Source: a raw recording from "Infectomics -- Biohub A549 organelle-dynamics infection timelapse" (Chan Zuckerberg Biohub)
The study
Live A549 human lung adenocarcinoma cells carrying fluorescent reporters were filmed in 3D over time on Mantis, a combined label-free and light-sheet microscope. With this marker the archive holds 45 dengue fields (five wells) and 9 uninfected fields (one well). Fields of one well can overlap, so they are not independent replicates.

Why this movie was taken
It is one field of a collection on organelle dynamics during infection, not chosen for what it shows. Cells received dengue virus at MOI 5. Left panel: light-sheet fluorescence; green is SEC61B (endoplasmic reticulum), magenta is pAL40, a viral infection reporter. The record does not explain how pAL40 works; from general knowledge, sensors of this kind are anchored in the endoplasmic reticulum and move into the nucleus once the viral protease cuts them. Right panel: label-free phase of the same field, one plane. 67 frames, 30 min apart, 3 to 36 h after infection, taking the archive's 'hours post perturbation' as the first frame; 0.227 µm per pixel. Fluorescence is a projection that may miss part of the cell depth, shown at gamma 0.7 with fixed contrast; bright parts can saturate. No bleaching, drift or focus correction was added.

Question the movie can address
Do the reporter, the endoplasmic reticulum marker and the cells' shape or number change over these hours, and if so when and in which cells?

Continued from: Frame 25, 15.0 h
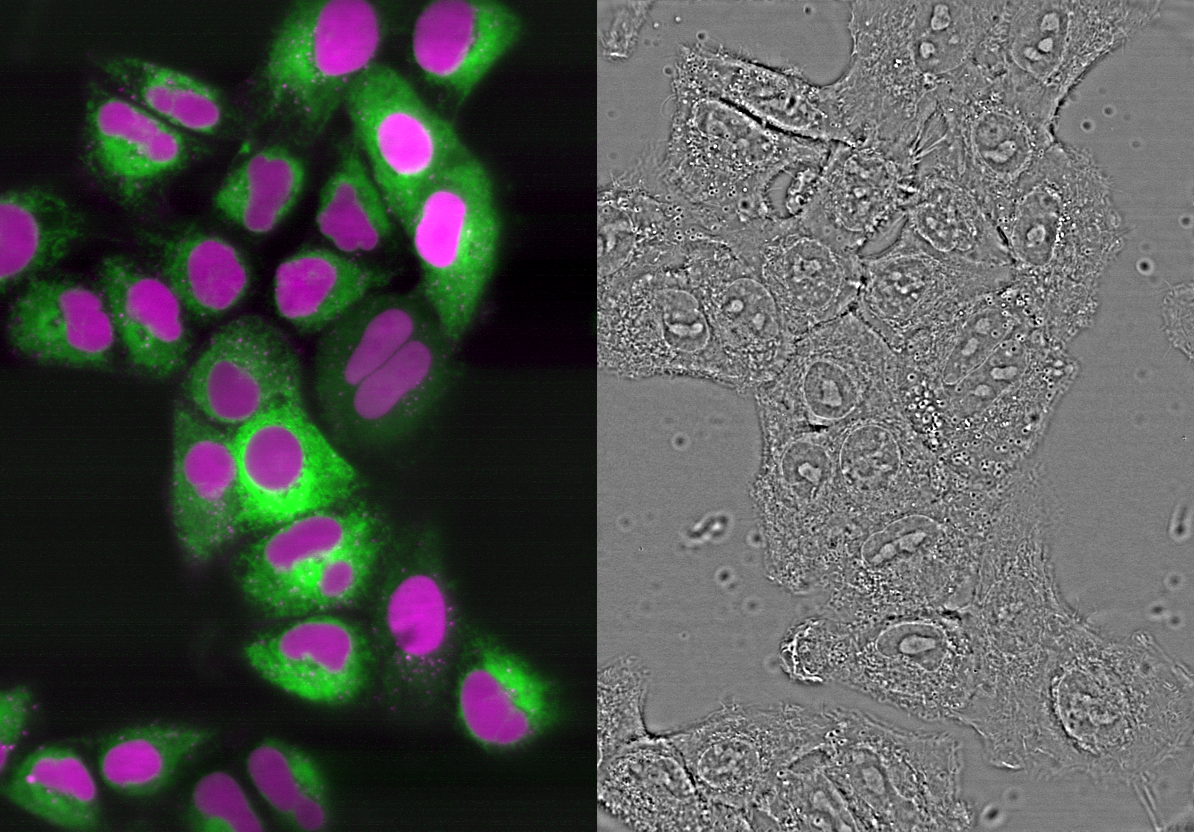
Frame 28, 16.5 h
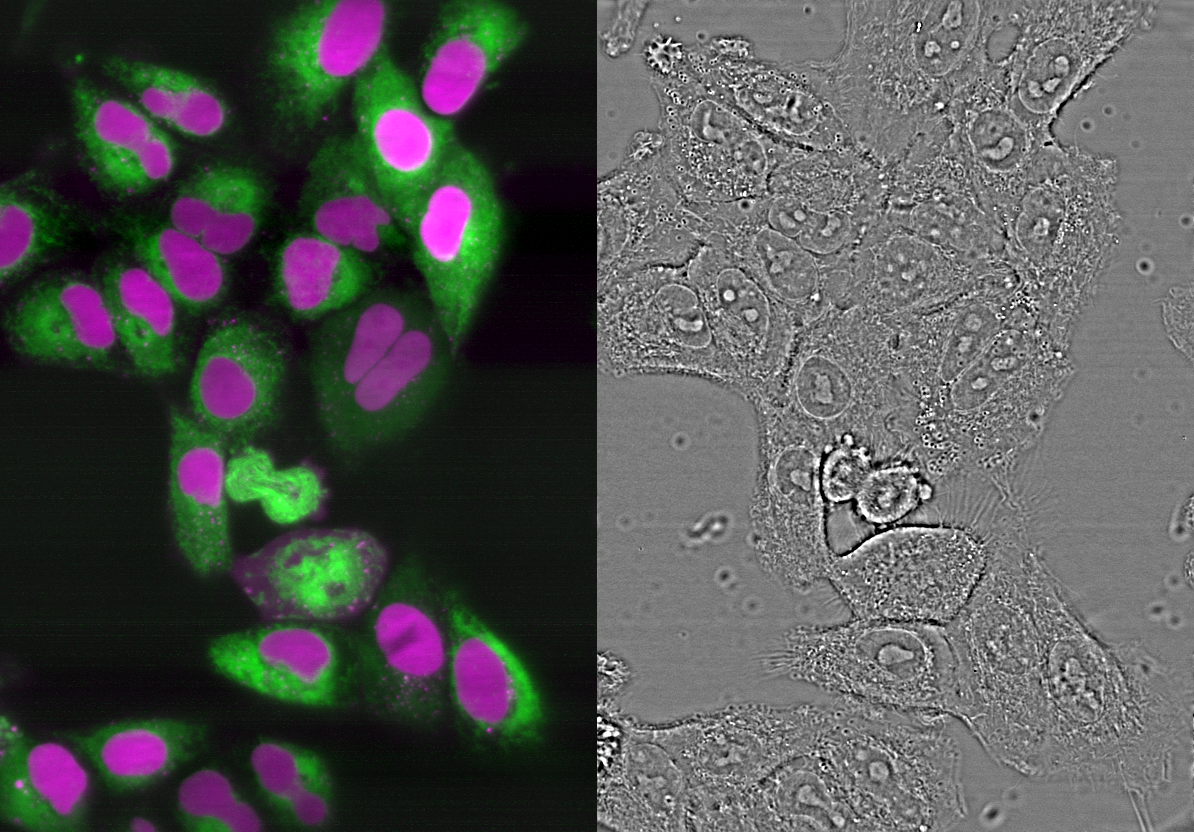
Division now reaches the brightest SEC61B cell and its two-nucleus neighbour below. In the brightest cell, nuclear pAL40 drops by 16.0 h while an ER-marked fold or strand cuts into the nuclear area, suggesting that the envelope is breaking down. By 16.5 h this cell has become two blebbing, rounded daughters joined by a SEC61B-rich neck, probably in late cytokinesis, with no nuclear pAL40 yet.

In the neighbour, both nuclear pAL40 signals vanish together by 16.5 h, as expected if nuclei in one cytoplasm enter mitosis in step. Its ER gathers centrally around irregular clear zones, probably chromosomes, while pAL40 appears in the ER-poor rim. This supports the earlier inference that the fragment disperses rather than being lost. Two unequal nuclei suggest an earlier division error, so its spindle may be abnormal.

Among the recently divided upper-left cells, some nuclei remain lobed, one now distinctly bilobed. The SEC61B-poor pair and most other interphase cells keep their pAL40 and a largely reticular ER.

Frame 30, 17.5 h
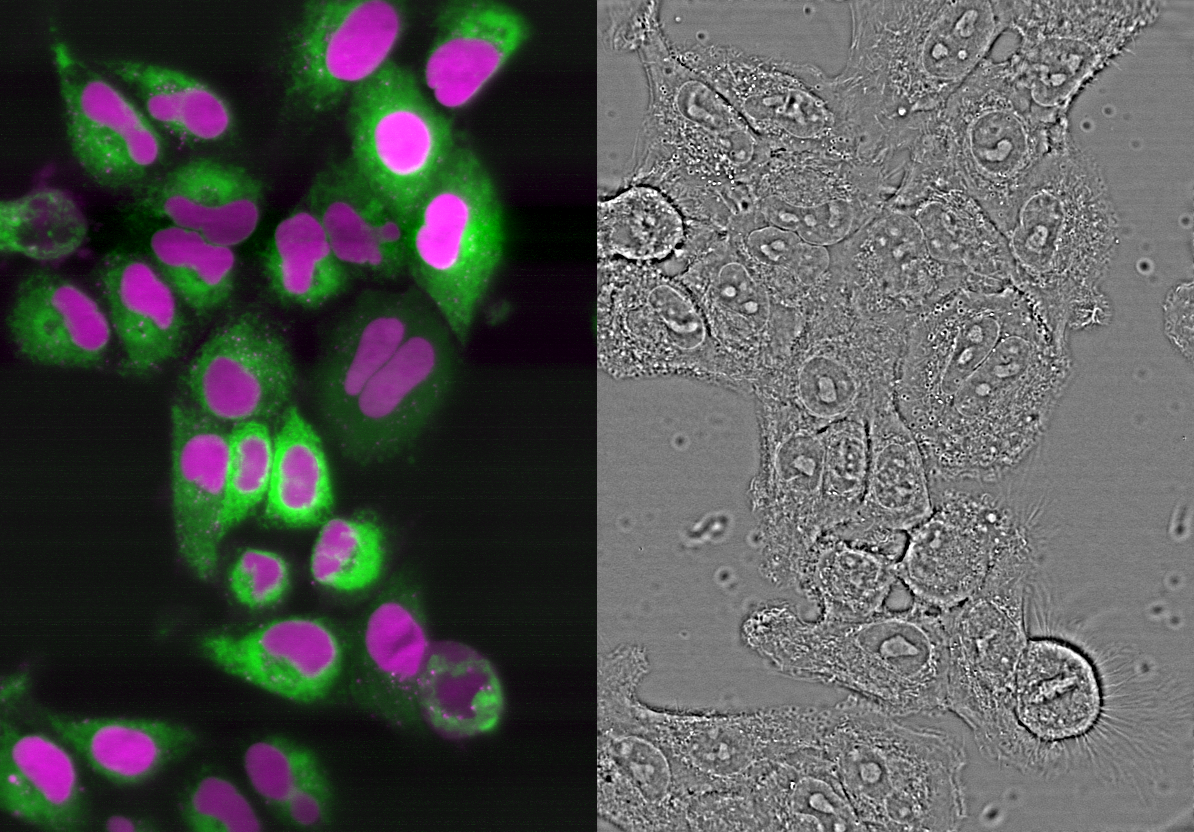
The A549 cells keep cycling: two divisions finish and two more cells enter mitosis. The brightest SEC61B cell's daughters regain nuclear pAL40 by 17.0 h and are flattening by 17.5 h, again consistent with re-import of fragment cut earlier.

Its two-nucleus neighbour has a single elongated ER-free zone at 17.0 h, with two parallel bands in phase, probably separating chromosomes. By 17.5 h it has become two unequal daughters, so the two chromosome sets probably pooled on one largely bipolar spindle. The larger daughter's nucleus is crossed by ER strands, perhaps because its envelope reformed around uneven chromosome masses.

The cell at the lower right and one at the left edge lose nuclear pAL40 by 17.0 h and round up by 17.5 h; the former shows a probable metaphase plate and retraction fibres.

Several nuclei from the 14 h divisions remain lobed, and one becomes more indented. The SEC61B-poor pair stays in interphase. I see no death, and the ER is at most beginning to gather beside some nuclei.

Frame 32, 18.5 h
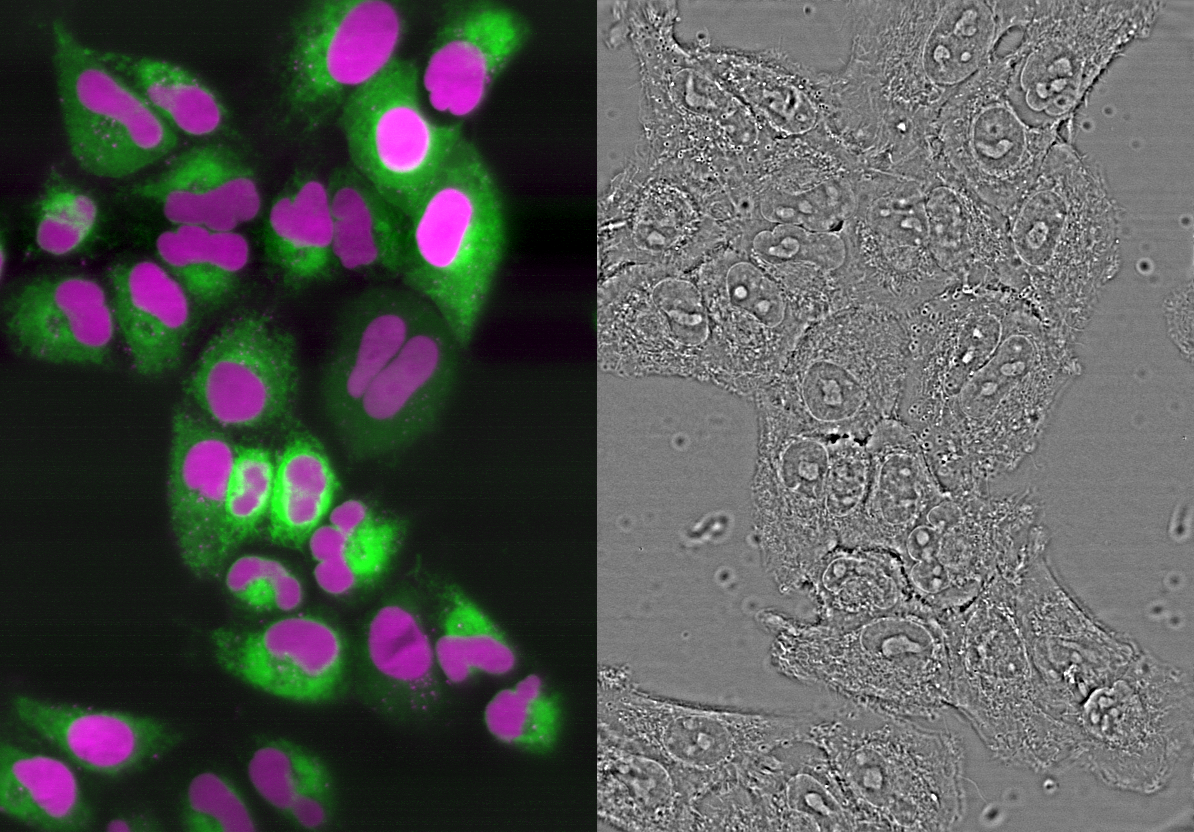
In these A549 cells the ER now concentrates beside the nucleus. Bright, compact SEC61B patches form next to many nuclei by 18.0-18.5 h while the peripheral network looks fainter. Dengue and Zika gather ER into perinuclear replication compartments in other work (PMC10754076), and uninfected fields show no such concentration at these hours, so replication membranes are a likely explanation, though no viral protein is marked here.

The cell in metaphase at the lower right divides. By 18.0 h its daughters are flat, with smooth pAL40-positive nuclei, again consistent with re-import of fragment cut earlier; by 18.5 h both nuclei are indented and lobed. The left-edge cell also exits mitosis, and one daughter has ER folds in its nucleus.

The two-nucleus cell's larger daughter resolves into about three nuclear lobes around compact ER, fitting uneven chromosome masses, and the smaller one's nucleus curves into a horseshoe. The brightest SEC61B cell's daughters develop deeper, ER-lined folds. Dengue membranes could crowd these nuclei, but uninfected daughters also fold their nuclei around ER after division, so centrosome-centred forces or faulty reassembly may be enough. The SEC61B-poor pair stays in interphase, and I see no death.

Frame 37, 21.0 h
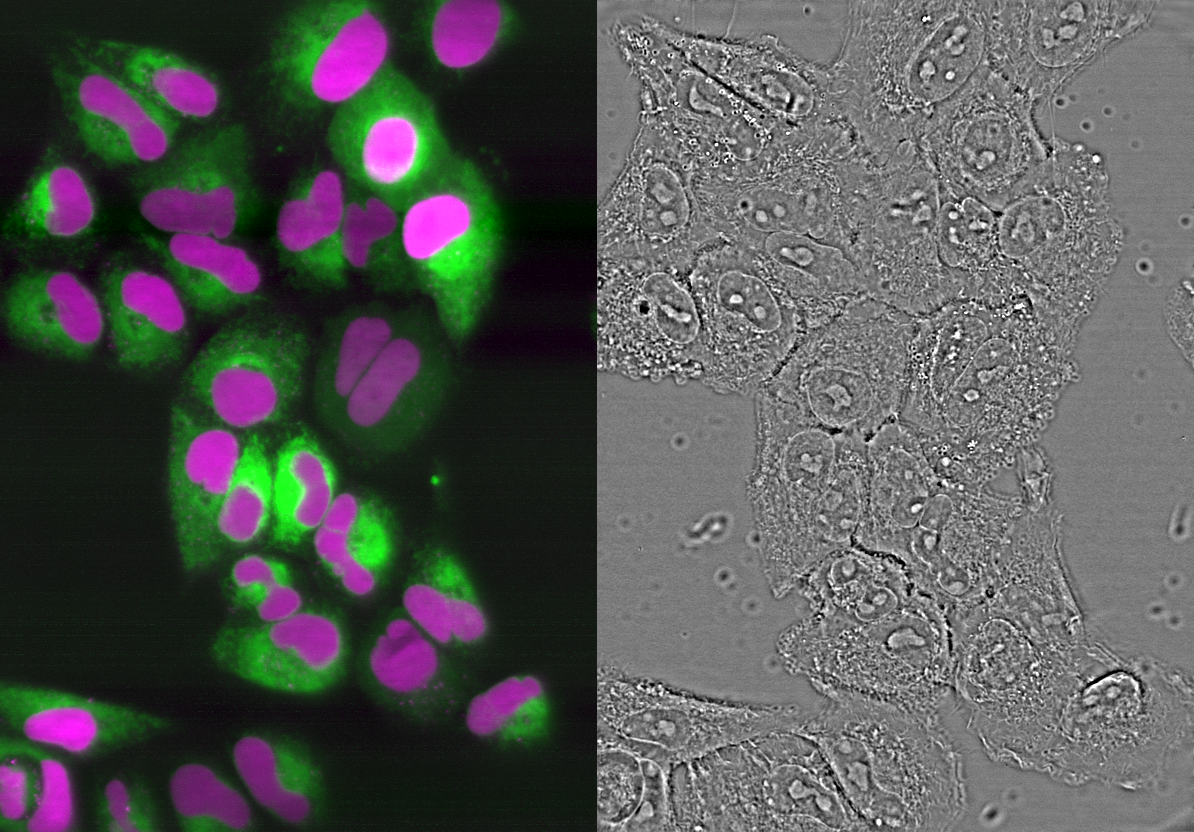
The gathered ER persists beside A549 nuclei while the nuclei that folded after mitosis diverge. In the brightest SEC61B cell's left daughter, the ER-crossed nucleus becomes a compact oval by about 20 h, with ER gathered to one side; its sister settles into a kidney shape around bright ER. The left-edge daughter and the upper-right cell also smooth, favouring delayed nuclear reshaping in these cells over progressive virus-driven crowding. By contrast, the small unequal daughter's horseshoe narrows toward two lobes, and one nucleus in the upper-left cluster becomes more irregular, so dengue-linked deformation remains possible.

Nuclear pAL40 is near a plateau across the field, though saturation hides further gains in the brightest nuclei. The elongated cell, which led the rise, is already about 30% below its 15 h level, so accumulation there has given way to loss, perhaps through reduced sensor supply, fragment turnover or bleaching.

At the lower-left corner, a further nucleus appears by 19.5 h, and at 21.0 h a round, ER-ringed nucleus lies against a crescent-shaped one. Phase shows a smooth circular boundary around the round body, so cell-in-cell engulfment is the likeliest reading, though overlap is possible. I see no clear division or death among the fully visible cells.

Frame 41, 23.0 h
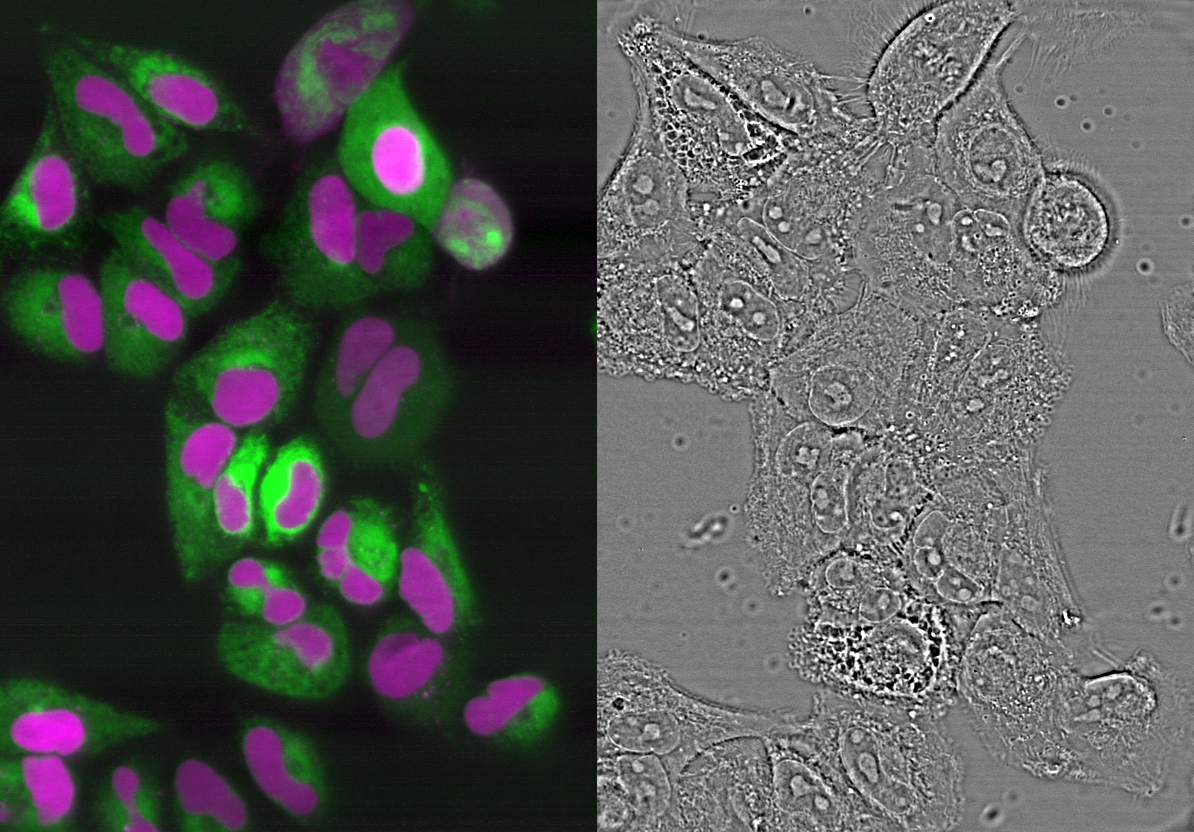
Two more strongly pAL40-positive A549 cells enter mitosis, so high reporter activation still permits cycling about 17 h after the nuclear signal first rose. In the lower cell of the upper-right pair, the nucleus shrinks and notches beside an ER focus at 22.5 h; by 23.0 h the cell is round, with dispersed pAL40 and retraction fibres. The large upper-edge cell goes from an intact nucleus to dispersed pAL40 within one 30 min step. Neither has divided yet.

Vacuolation recurs in two other cells: the one below the bilobed small cell, from about 21.5 h, and an upper-left cell, by 22.5-23.0 h. Both keep nuclear pAL40. Swollen endosomes are likely, and virus-linked stress is possible, but vacuoles reversed earlier.

Nuclear shape still diverges: a lobed lower-right nucleus smooths to an oval, while one in the left cluster folds deeper around ER. At the lower-left corner the enclosed round nucleus shrinks and its SEC61B breaks into puncta by 21.5-22.0 h. By 23.0 h it is almost gone and its neighbour's crescent nucleus has filled out, which favours breakdown of an engulfed cell, though it could also have left the field. Nuclear pAL40 in the dim SEC61B-poor pair begins to fall.

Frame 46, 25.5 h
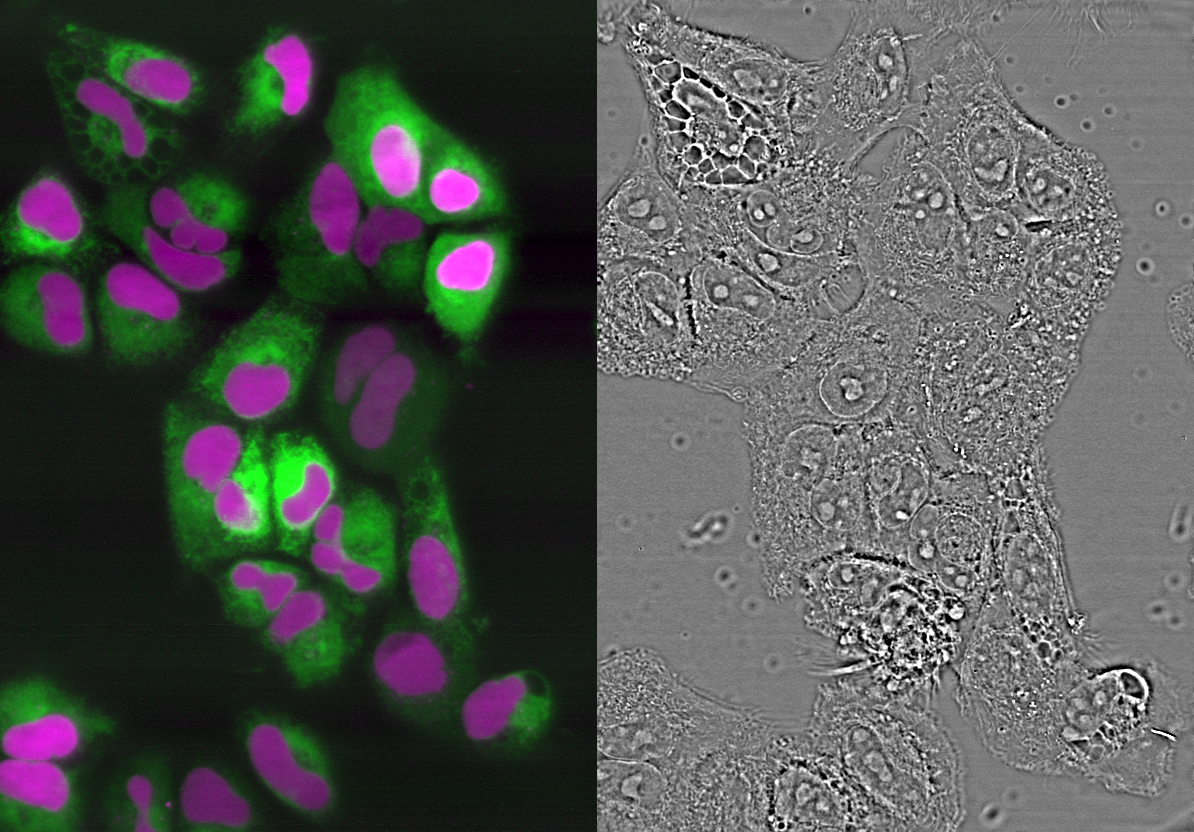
Vacuolation now spreads and intensifies among pAL40-positive A549 cells. In the upper-left cell, compartments enlarge steadily into a honeycomb, with SEC61B confined to thin walls between them. Smaller sets appear in the lower-right cell from 24.0 h, its elongated neighbour by 25.0 h and a lower-edge cell by 25.5 h. Swollen endosomes squeezing the ER would fit, but so would ER dilation: Zika virus produces ER-derived vacuoles that end in paraptosis-like death in other work (PMC6971992). Uninfected fields show only an occasional cell with a few vacuoles, so the spread is probably linked to infection.

The vacuolated cell below the bilobed one swells until 25.0 h, then abruptly contracts by 25.5 h into a blebbing, irregular mass in phase. It keeps nuclear pAL40, so early injury or another reversible collapse is possible; death is not established.

Both mitotic cells divide by 23.5 h, and their visible daughters regain nuclear pAL40 and flatten. One upper-left interphase nucleus resolves into several rounded lobes around ER, so deformation is still progressing there. The SEC61B-poor pair's nuclear pAL40 is down by about a third from its peak near 20 h.

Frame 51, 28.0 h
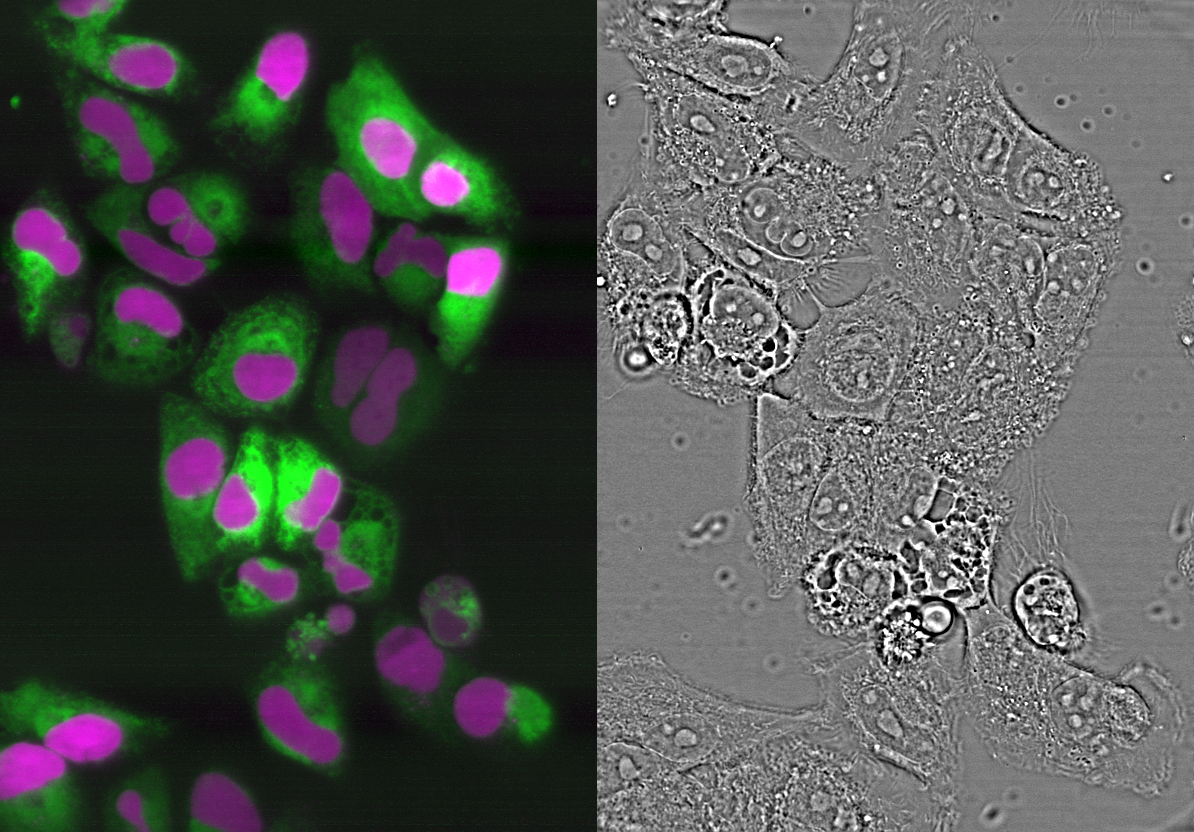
A549 cells now start dying. The vacuolated cell that contracted at 25.5 h becomes a rounded granular mass by 26.0 h and loses most of its pAL40, so that collapse was the onset of death. A left-cluster neighbour, flat at 27.0 h with little obvious vacuolation, shrinks to a dim, blebbing remnant by 27.5 h. The elongated vacuolated cell contracts at 26.5 h and stays rounded, tethered by retraction fibres. Its nuclear pAL40 disperses and fades; without chromosome bands or daughters, death seems likelier than mitosis. The reporter loss probably reflects failing nuclear and plasma membranes rather than lost protease activity.

Vacuoles enlarge in the bilobed cell, the small unequal daughter and another left-cluster cell, thinning SEC61B around them, yet shrink in the upper-left and lower-right cells, which keep nuclear pAL40. Vacuolation is therefore not a commitment to die. Many pAL40-positive cells survive, so strong reporter alone does not mark the cells that die. Even so, uninfected fields imaged the same way show no such shrunken remnants at these hours, whereas other dengue wells do, which makes dengue cytopathology likelier than culture or imaging stress. I see no division.

